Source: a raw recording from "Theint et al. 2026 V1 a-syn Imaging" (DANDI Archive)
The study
Lewy body dementias involve alpha-synuclein aggregates in cortical neurons and impaired visual perception. The authors inject primary visual cortex (V1) of Thy1-jRGECO1a mice with alpha-synuclein pre-formed fibrils, which seed aggregates, or a control solution, and image the awake mice through a cranial window over the following months.

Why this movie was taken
It is one of many recordings made to compare spontaneous and visually evoked activity; nobody chose it for what it shows. It is from 6 months after injection; the file does not say which injection. Two-photon imaging, upper layers of V1, head-fixed. Left: jRGECO1a fluorescence, brighter when neurons and their processes fire; it does not report aggregates. Right: same field, dF/F against each pixel's 30th percentile in the clip, 0% (black) to +60% (white); faint flickering grain is photon noise. By protocol, gratings in one of 8 directions last 1 s, with 3 s of gray between; onsets and directions are not in the file. 150 frames, 0 to 59.6 s, each averaging 4 raw frames (10 Hz); pixels 1.1 µm. Rigidly aligned and smoothed; motion in depth and bleaching are uncorrected. The view may be rotated or mirrored.

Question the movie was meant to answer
Which neurons or processes in this field, if any, change in fluorescence during the grating session, when and where?

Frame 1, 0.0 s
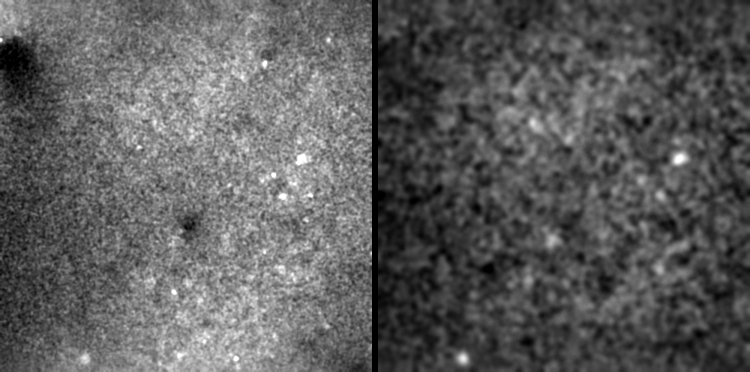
This is the upper V1 of an awake mouse, where pyramidal neurons mingle dendrites and axons in a dense neuropil. In Thy1-jRGECO1a mice the indicator sits mainly in glutamatergic pyramidal neurons. When they spike, calcium enters through voltage-gated channels and binds jRGECO1a, which brightens quickly; in V1 cells of these lines it loses half its signal in only 0.11-0.18 s [PMC6181368], so fluorescence that lasts longer usually means continued firing or slow calcium clearance. Gratings normally drive V1 through the thalamus, and individual neurons prefer particular orientations or directions, so each stimulus should recruit a different sparse subset. The recording asks whether that happens here, 6 months after an injection that may or may not have seeded alpha-synuclein aggregates.

The neuropil supplies most of the fluorescence as a diffuse haze, with no clearly outlined cell bodies. The dark patches, a large one at the edge and a small one near the centre, are probably blood vessels, which lack indicator. Many of the compact bright puncta are probably indicator stored in lysosomes, where it glows without reporting calcium [PMC4846379]. Two compact structures, one among the bright puncta and one at the lower edge, stand roughly 40-50% above their own baselines, probably through calcium entry. The whole field is also raised by about 15%. The large vessel's lumen shares in it, so this field-wide part is not purely local calcium. With stimulus timing unknown, the two compact signals could be spontaneous or evoked.

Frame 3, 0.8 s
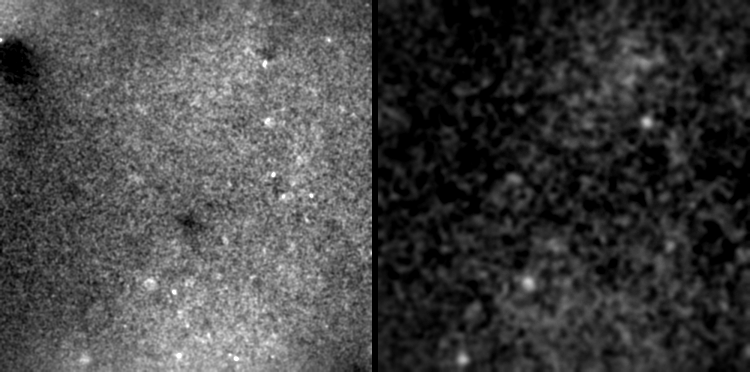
The active set is turning over while diffuse brightness falls. The compact structure among the bright puncta is still strong at 0.4 s and lost by 0.8 s, which this indicator can follow if firing simply stopped. The lower-edge structure holds through 0.4 s and is still clearly raised at 0.8 s, so its firing or calcium lasts longer. A site just below the small central vessel peaks at 0.4 s and is fading by 0.8 s, whereas a neighbour lower down, already raised at 0.0 s, strengthens throughout. Another site appears by 0.8 s near the puncta. Separate dendrites, axons or small parts of cells are therefore active on overlapping but different schedules.

The broad fall from about 16% to 6% above baseline need not be lost activity. The lumen of the large vessel, which holds no indicator, dims abruptly with the tissue, so some of the light was probably stray light reaching the detector, with ending synaptic input as a possible further part. The brightest puncta barely change, which argues against a large focus shift. Neither a grating response nor spontaneous activity can be singled out yet.

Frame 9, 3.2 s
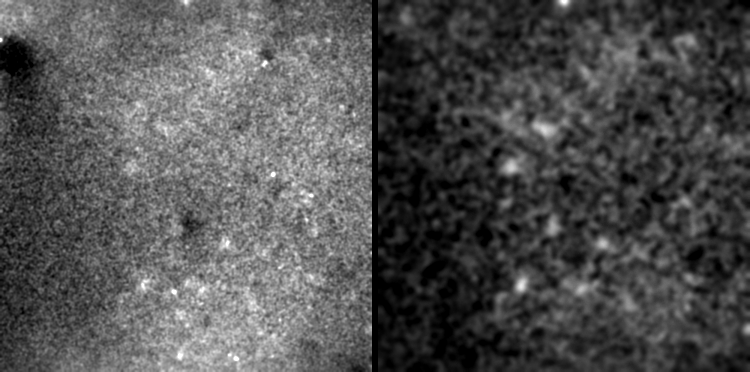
Small groups of neuronal processes are firing in turn, and by 3.2 s several are active together. The clearest transient arises among the bright puncta: absent at 1.2 s, about 47% above its surroundings at 1.6 and 2.0 s, still about 35% at 2.4 s and near baseline by 2.8 s. Because jRGECO1a itself decays within a few tenths of a second, a signal this long implies a train of spikes or slow calcium clearance over roughly 1 s. Nearby puncta hold steady, which argues against a focus shift there. The earlier sites are nearly gone by 1.6 s, and the lower-edge structure is back at baseline by 2.0 s.

At 3.2 s, separate compact sites brighten above and below the small vessel while the upper neuropil rises modestly. Shared input, perhaps a grating, could recruit them together, but spontaneous cortical activity or arousal could too. Much of the neuropil near the large vessel stays low, so recruitment is partial.

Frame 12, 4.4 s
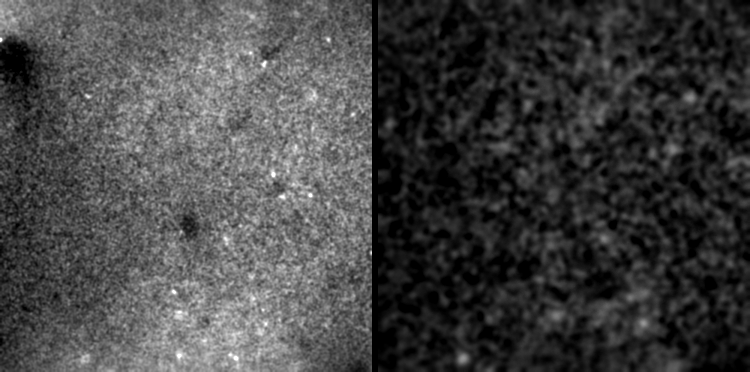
The group active at 3.2 s breaks up, and by 4.0 s the lower-edge structure fires again. It was at baseline from 2.0 to 3.6 s, then jumps to about 36% above its surroundings at 4.0 s and holds at 4.4 s. The site just below the small vessel, active at 0.4 s, brightens with it. This pair therefore returns about 4 s after it was active at the start, the interval between gratings, and a visual drive is a reasonable guess after two appearances.

The diffuse rise at 3.6 and 4.0 s has at least two parts. A patch of upper neuropil is brighter than the rest at 3.6 s, as summed calcium in many dendrites and axons would be after a brief input volley. But the lumen of the large vessel brightens by a similar absolute amount to the tissue and is dark again by 4.4 s, so much of the field-wide rise is probably stray light, perhaps from the stimulus screen. The brightest puncta keep their brightness, so a large change of focus is unlikely. By 4.4 s the diffuse signal has halved while the lower-edge structure has not.

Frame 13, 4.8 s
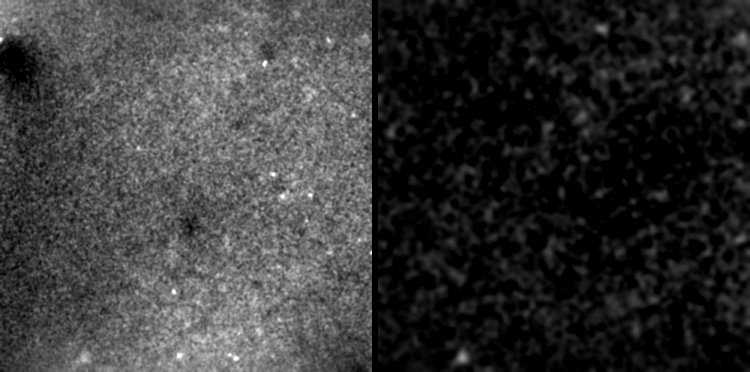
The neuropil falls close to its own baseline almost everywhere by 4.8 s, while the lower-edge structure keeps firing. That structure stays about 39% above its surroundings, as high as at 4.0 s. Since jRGECO1a would lose most of its signal within 0.4 s, its calcium is probably being renewed by further spikes or is slow to clear. It is broader and softer than the puncta, about 10 µm across including blur, so it may be a thick dendrite or part of a cell body. Its persistence during a field-wide drop also shows that it does not simply follow the surrounding brightness.

The diffuse fall probably combines the end of the stray light with a lull in shared input to many dendrites and axons; a brief drop in neuropil activity just after a stimulus is possible, but one case cannot show it. A weaker site also appears in the uppermost tissue.

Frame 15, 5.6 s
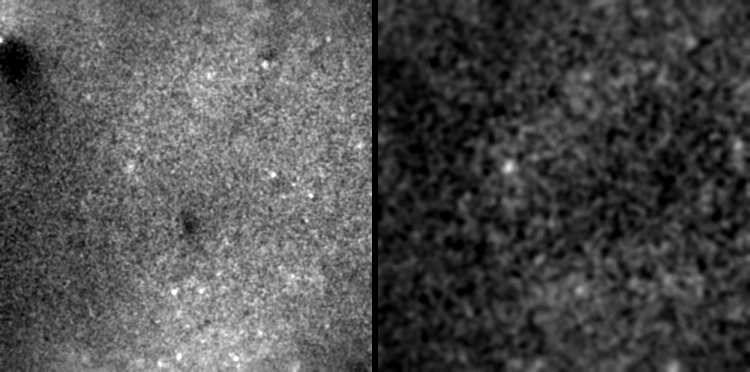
The neuropil has entered another diffuse rise, with fluorescence climbing from near baseline at 4.8 s through 5.2 s to about 10% at 5.6 s, most clearly in the lower and upper central tissue. Many dendrites and axons are probably sharing a new volley of input. It starts about 1.2 s after the lower-edge structure fired at 4.0 s, so if that firing marked a grating, this rise would be a late or rebound phase; spontaneous or arousal-related input could do the same.

Individual processes turn over faster. A site in the upper neuropil is bright at 5.2 s and gone by 5.6 s, one at the field's edge is still raised at 5.6 s, and a stronger one appears at 5.6 s above the small vessel toward the large one. The lower-edge structure, still about 36% above its surroundings at 5.2 s, halves by 5.6 s. Its response has thus lasted some 1.2 s before decaying, longer than the indicator alone would hold it.

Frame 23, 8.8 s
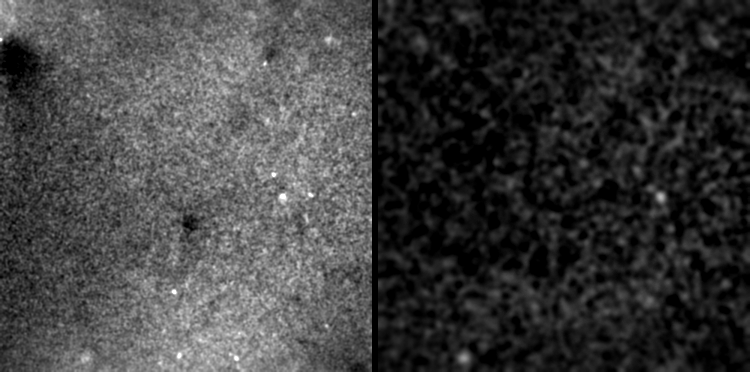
The diffuse volley peaks near 6.0 s and recruits a cluster of processes in the lower tissue, after which activity passes to other sites, and at 8.0 s the lower-edge structure fires for the third time. At 6.0 s three compact structures in the lower tissue brighten sharply while the neuropil is raised, and the site above the small vessel persists from 5.6 s. By 6.8 s that site and two of the three have faded, the third stays active to 7.6 s, and others have lit up. Two neighbours toward the large-vessel side then take turns, one fading as the other peaks at 7.6 s, probably distinct dendrites or axons bursting separately. The upper neuropil falls first while the lower lags.

The lower-edge structure jumps from baseline to about 37% above its surroundings at 8.0 s and stays there through 8.8 s, with the site just below the small vessel active at 8.0 and 8.4 s. Onsets at 0.0 or earlier, 4.0 and 8.0 s match the 4 s grating interval, so these two are now good candidates for visually driven responses. The field also brightens at 8.0 s, vessel lumen included, so stray light probably contributes to that part. By 8.8 s most tissue is near baseline.

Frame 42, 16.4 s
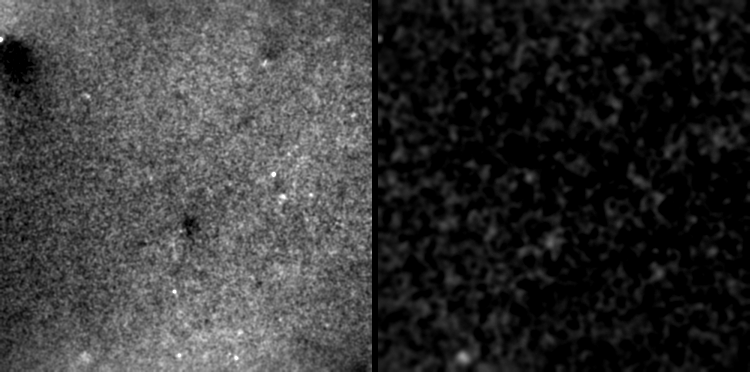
Separate processes fire briefly through a mostly quiet interval, and the lower-edge structure responds twice more on a 4 s rhythm. It rises from baseline to about 33% above its surroundings at 12.0 s and about 35% at 16.0 s, fading over the next second or so each time. The site just below the small vessel joins it, modestly at 12.0 s and strongly at 16.0 s, and a further site beyond the central puncta fires at 12.4 s. At 16.0 s the field brightens for a single sample, vessel lumen as much as tissue, and is back at baseline by 16.4 s. Such a flash is too uniform for calcium and is probably light from the stimulus, which makes a grating the likely cause of the compact responses.

Other activity ignores this rhythm. The lower neuropil is raised at 10.0 s while the upper is low, and a weak rise covers most of the field by 12.8 s. A strong pair in the lower tissue peaks at 14.0 s, and sites among, below and above the puncta are active around 14.8 to 15.6 s, the strongest reaching about 65%. These are probably spontaneous or delayed bursts in separate dendrites or axons.

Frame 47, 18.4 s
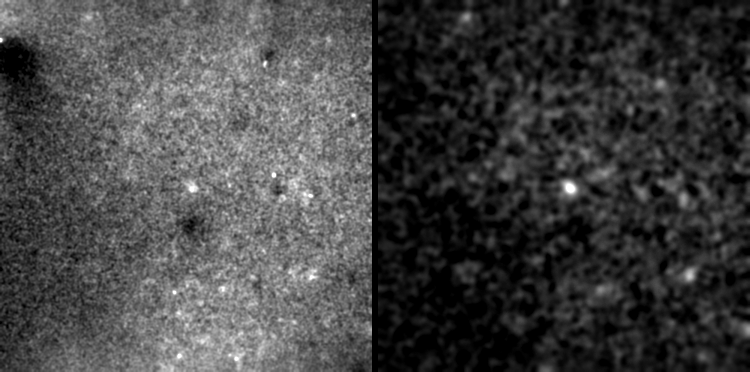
A new volley of shared input probably reaches the neuropil after a brief lull. Nearly all tissue is below baseline at 16.8 s, just after the flash and compact responses at 16.0 s, while the lower-edge structure and the site below the small vessel are still decaying. By 17.2 s a patch of upper neuropil brightens, with a compact site at its flank, and by 17.6 s the rise is broad. It is still present at 18.4 s, while tissue toward the large vessel stays low.

Individual processes are active at different times within it. One in the uppermost tissue is bright at 17.6 and 18.0 s, then lost. Another, just above the small vessel, is faint at 18.0 s and nearly 70% above its surroundings at 18.4 s, a fast rise consistent with a spike burst. It lies about 70 µm from the site active near 5.6 s, so it is a different structure.

The neuropil rise begins about 1.2 s after the presumed grating onset, the same delay as at 5.2 s, and the strong burst comes 2.4 s after it, in the gray period. A late effect of the stimulus or spontaneous firing could explain either.

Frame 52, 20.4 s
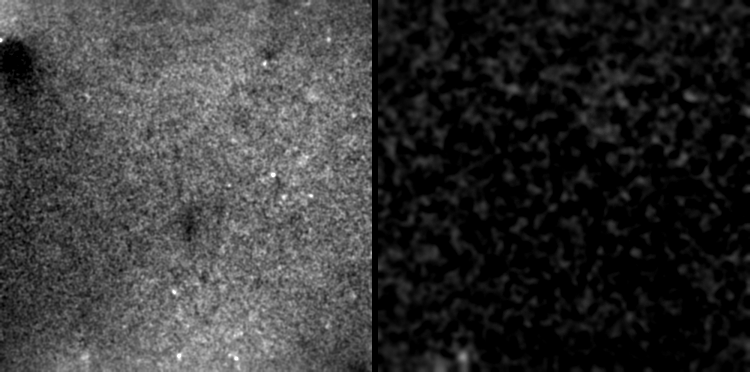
The process just above the small vessel gives one of the clearest calcium transients so far, and at 20.0 s the lower-edge structure fires again. After its abrupt rise at 18.4 s, the vessel-side process stays at 56, 45 and 42% above its surroundings through 19.6 s and falls to 16% at 20.0 s. jRGECO1a alone would decay far faster, so spiking probably continued or calcium cleared slowly for over a second. A site beyond the central puncta holds from 18.4 to 19.2 s and a neighbour brightens at 19.6 s, a handover between separate processes. The shared neuropil volley meanwhile shrinks toward the lower tissue at 18.8 s.

At 20.0 s the lower-edge structure rises to about 43%, its sixth onset at 4 s spacing, and a process in the upper tissue among the puncta reaches about 40%. That one occupies the same spot as the process bright at 0.0 s and has been silent at the intervening onsets, as expected of a neuron that prefers certain grating directions. The field brightens with them, vessel lumen included, so the diffuse rise is probably mostly stray light. By 20.4 s it has gone, while the lower-edge response continues.

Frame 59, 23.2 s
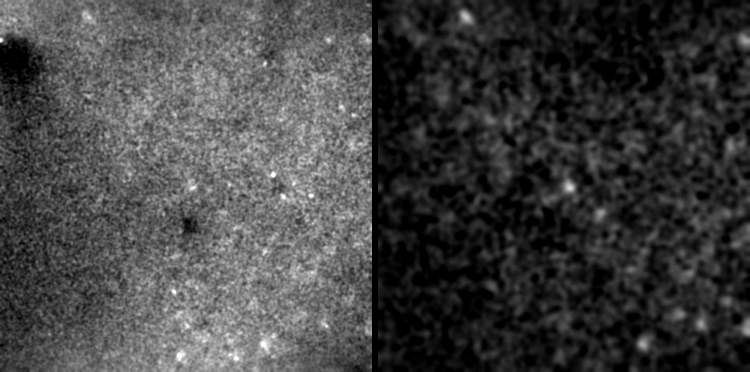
A quiet spell follows the 20.0 s responses, then gives way to another shared neuropil volley. Tissue falls below its baseline by 20.8 s and is lowest, about 8% down, at 21.2 s, consistent with withdrawn or suppressed input after the presumed grating; the earlier lulls near 4.8 and 16.8 s also followed an onset. A faint recovery at 21.6 s is broad by 22.4 s, strongest in the lower tissue, then includes more of the upper tissue by 23.2 s.

Individual processes join in sequence. One in the lower tissue, absent at 21.6 s, is very bright at 22.4 s and stays near 40% above its surroundings to 23.2 s, too long for one brief burst with this indicator. Another near the top edge lights up at 22.8 s and stays on. At 23.2 s the process just above the small vessel fires again, at the same spot as at 18.4 s to within about 1 µm, so it is almost certainly the same structure. Both of its bursts fall in the late gray period, about 2.4 and 3.2 s after an onset, so it does not behave like the lower-edge structure.

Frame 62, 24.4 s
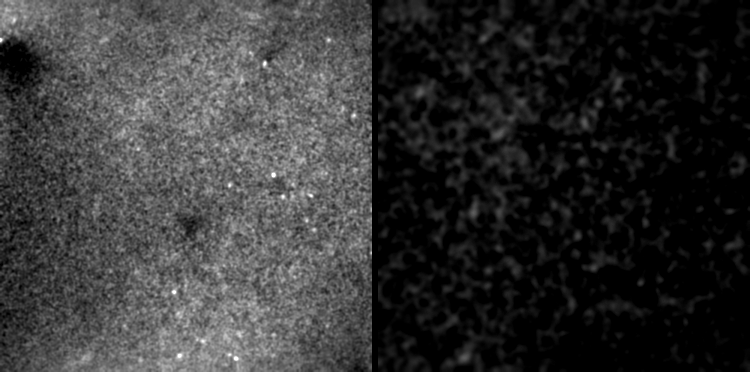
The shared volley now winds down while the lower-edge structure begins another, weaker response. The lower neuropil, raised first, dims by 23.6 s, while the upper tissue holds until then and fades through 24.0 s. By 24.4 s only a weak residue remains toward the large vessel. Input probably reached these regions at slightly different times, and summed calcium then cleared from each.

The process above the small vessel is at about 37% at 23.6 s and 8% by 24.0 s, consistent with calcium clearing after a short burst. The lower compact sites vanish within 0.4 s, which jRGECO1a in these mice can follow once firing stops [PMC6181368], so no change of focus is needed.

At 24.0 and 24.4 s the lower-edge structure is about 25 and 23% above its surroundings, on time for the 4 s rhythm but lower than at most earlier onsets. A weaker response to this grating, perhaps because of its direction or the mouse's state, is plausible, though measurement noise is not small.

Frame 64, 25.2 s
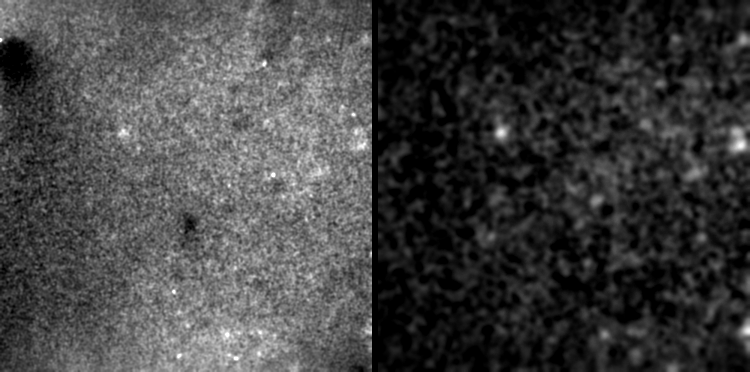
A small set of processes starts firing as a weak new rise spreads through the upper neuropil. One compact structure in the upper tissue, on the large-vessel side, appears at 24.8 s and is brighter and broader at 25.2 s, as expected if calcium builds through a spike burst in a dendrite or a small part of a cell. Beyond the central puncta, a site at the field's edge is faint at 24.8 s and becomes a bright adjacent pair by 25.2 s, while another lights up higher along that edge. Its main member was also active near 5.6 and 13.2 s, so it fires repeatedly and all three times between onsets, about 1.2 to 1.6 s after one.

The neuropil rise is weaker than the 22.4 s volley, so shared input is probably modest. It begins about 0.8 s after the 24.0 s onset, slightly earlier than the recoveries after 4.0, 16.0 and 20.0 s. The lower-edge structure is meanwhile finishing its response.

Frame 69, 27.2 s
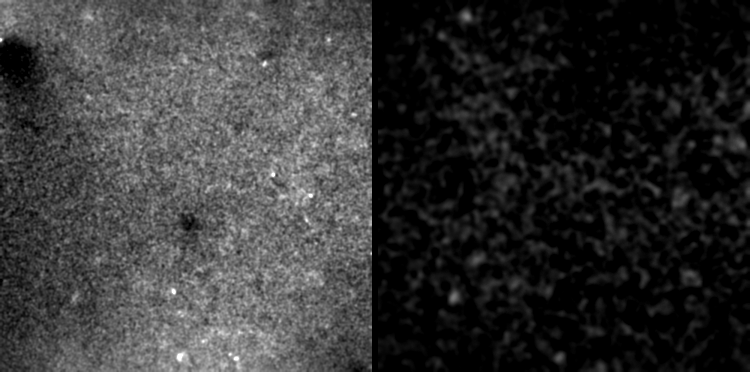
The network settles into a lull instead of building another strong volley. The weak neuropil rise shrinks by 25.6 s, leaves a faint residue through 26.4 s, and by 26.8 s much of the upper tissue is near or below its baseline. Shared input was probably brief or weak, so summed calcium cleared quickly. By the established rhythm no grating should begin in this interval, and the lower-edge structure is indeed silent.

The compact interior site is lost between 25.2 and 25.6 s, which fits an indicator this fast once spiking stops. The edge pair dims, though part remains at 25.6 s. The process just above the small vessel is weakly raised, roughly 20-30% above its surroundings, from 26.0 to 26.8 s, again in the second half of the gray period. A soft site near the top edge appears at 26.8 s and persists, dimmer, at 27.2 s, where a process was also active at 22.8 s. Such off-rhythm firing is probably spontaneous or delayed activity in the local network.

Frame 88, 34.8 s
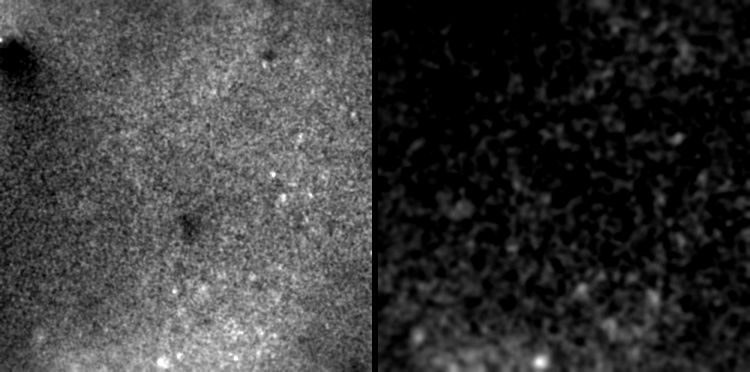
The network stays mostly quiet between two further stimulus-timed responses, then the lower tissue brightens by itself. At 28.0 s the lower-edge structure (about 31%), the site just below the small vessel (about 41%) and one beyond the central puncta fire together. At 32.0 s the lower-edge structure (35%, then 43%) fires with the process among the puncta and a site in the lower tissue, the same trio that was bright at 0.0 s. Their return after 32 s, or eight onsets, would follow if eight directions were shown in a fixed order. Both onsets carry a field-wide flash shared by the vessel lumen and gone 0.4 to 0.8 s later, probably stray light.

Between onsets, the top-edge process is active from 30.8 to 31.6 s.

From 33.2 s the lower neuropil rises, reaching about 10% at 34.0 s while tissue near the large vessel falls below baseline, and a process at the lower border stays 25-45% raised for about 1.6 s. That sustained signal suggests local firing, but the brightest persistent puncta dim by about a tenth, so some movement in depth probably contributes to the regional change.

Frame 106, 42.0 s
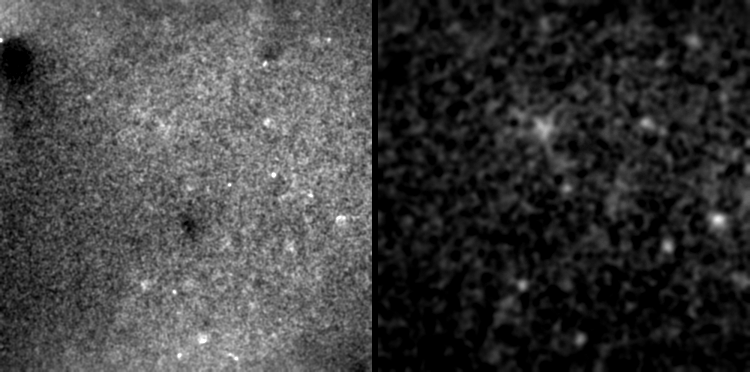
The neuropil passes through two deep lulls, each followed by a broader rise, while the lower-edge structure keeps responding every 4 s, at 36.0 s (about 30%) and 40.0 s (about 41%). The site below the small vessel joins both times, more strongly at 40.0 s, when one beyond the central puncta fires too.

From 36.8 to 37.6 s diffuse fluorescence drops by up to 15%, everywhere. The bright, probably calcium-insensitive puncta keep their brightness, so falling laser power or gross loss of focus is unlikely, and a pause in neuropil activity fits best; the vessel lumen darkens too, probably because it collects haze from tissue around it. The pause begins about 0.8 s after an onset, like the shallower lull by 40.8 s, but is much deeper, so arousal or network state may add to it.

Activity returns by 38.4 s, with a lower process firing from 38.8 to 39.6 s. Near 42.0 s several processes are active together: a site near the field's edge that peaks at 41.6 s, a star-shaped structure with fine arms in the upper tissue, probably a dendritic branch point, and the process above the small vessel. This group falls between onsets.

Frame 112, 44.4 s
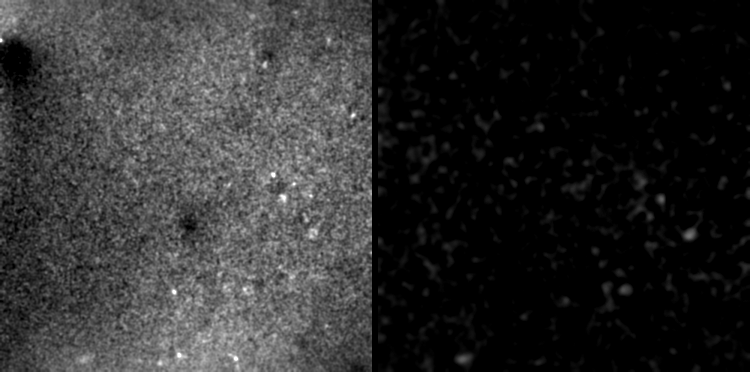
The process just above the small vessel gives the strongest calcium transient so far as the 42.0 s neuropil event winds down. Already rising at 42.0 s, it reaches about 76% above its surroundings at 42.4 s, holds at 42.8 s, stays above 50% through 43.6 s and falls to about 21% at 44.0 s. A plateau of over a second with this fast indicator implies sustained or repeated spiking, and the final fall is within its decay speed. Its position matches the structure active at 18.4 and 23.2 s to within about 1 µm, so one process fires repeatedly, each time in the gray period.

The star-shaped structure blends into a diffuse upper-neuropil rise at 42.4 s and leaves a trace at 42.8 s, consistent with clearing dendritic calcium. The edge site, active from 41.2 to 42.0 s, is gone by 42.4 s.

The faint field-wide rise at 43.6 s also appears in the vessel lumen, so stray light from the next stimulus probably contributes. At 44.0 and 44.4 s the lower-edge structure responds at about 19 and 26%, and a site beyond the central puncta joins it. By 44.4 s nearly all other tissue is below baseline, as after several earlier onsets.

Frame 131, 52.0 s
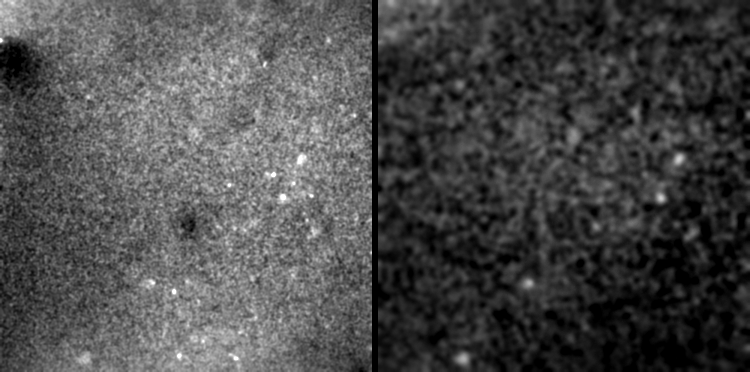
The neuropil stays near or below baseline for most of this interval, while single processes fire at different times and the lower-edge structure responds at 48.0 and 52.0 s. Near 45.2 s the lower tissue brightens while the upper does not, and one very bright process there then fades over 45.6 to 46.4 s, as a spike burst would; the regional change resembles that at 34 s, where movement may contribute. A lower process reaches about 70% at 47.2 s and one in the upper tissue is bright at 49.6 s. Two more fire from 50.4 s, one of them among the puncta.

At 48.0 s the site below the small vessel (about 37%) outshines the lower-edge structure (15%, then 25%), and by 48.8 s the neuropil is nearly 9% below baseline.

The broad rise at 51.6 and 52.0 s is also strong in the vessel lumen, so it is probably largely stray light from a grating. With it, at 52.0 s, the lower-edge structure (38%) fires with the process among the puncta seen at 0.0, 20.0 and 32.0 s. Two of those times are 20 s apart and the other pair repeats the spacing 32 s later, which fits tuning to two of eight directions shown in a fixed order.

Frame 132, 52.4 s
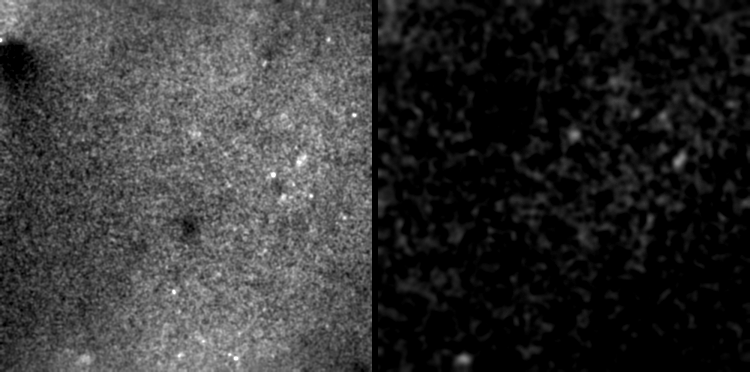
The stimulus-timed processes outlast a field-wide fall in brightness. The lower-edge structure stays about 38% above its surroundings and the process among the central puncta about 35%, both nearly unchanged since 52.0 s, so their firing or calcium continues. The vessel lumen loses brightness together with the tissue within 0.4 s, so the collapse is probably mainly the end of stray light, with any calcium change in the neuropil a smaller part.

One soft, compact process in the upper tissue stays about as bright while its surroundings dim, so its calcium is probably raised by local spiking. Another central site and the one in the lower tissue below the small vessel are lost, which a fast indicator allows once spikes stop. The brightest puncta keep their brightness, so a large shift in depth is unlikely.

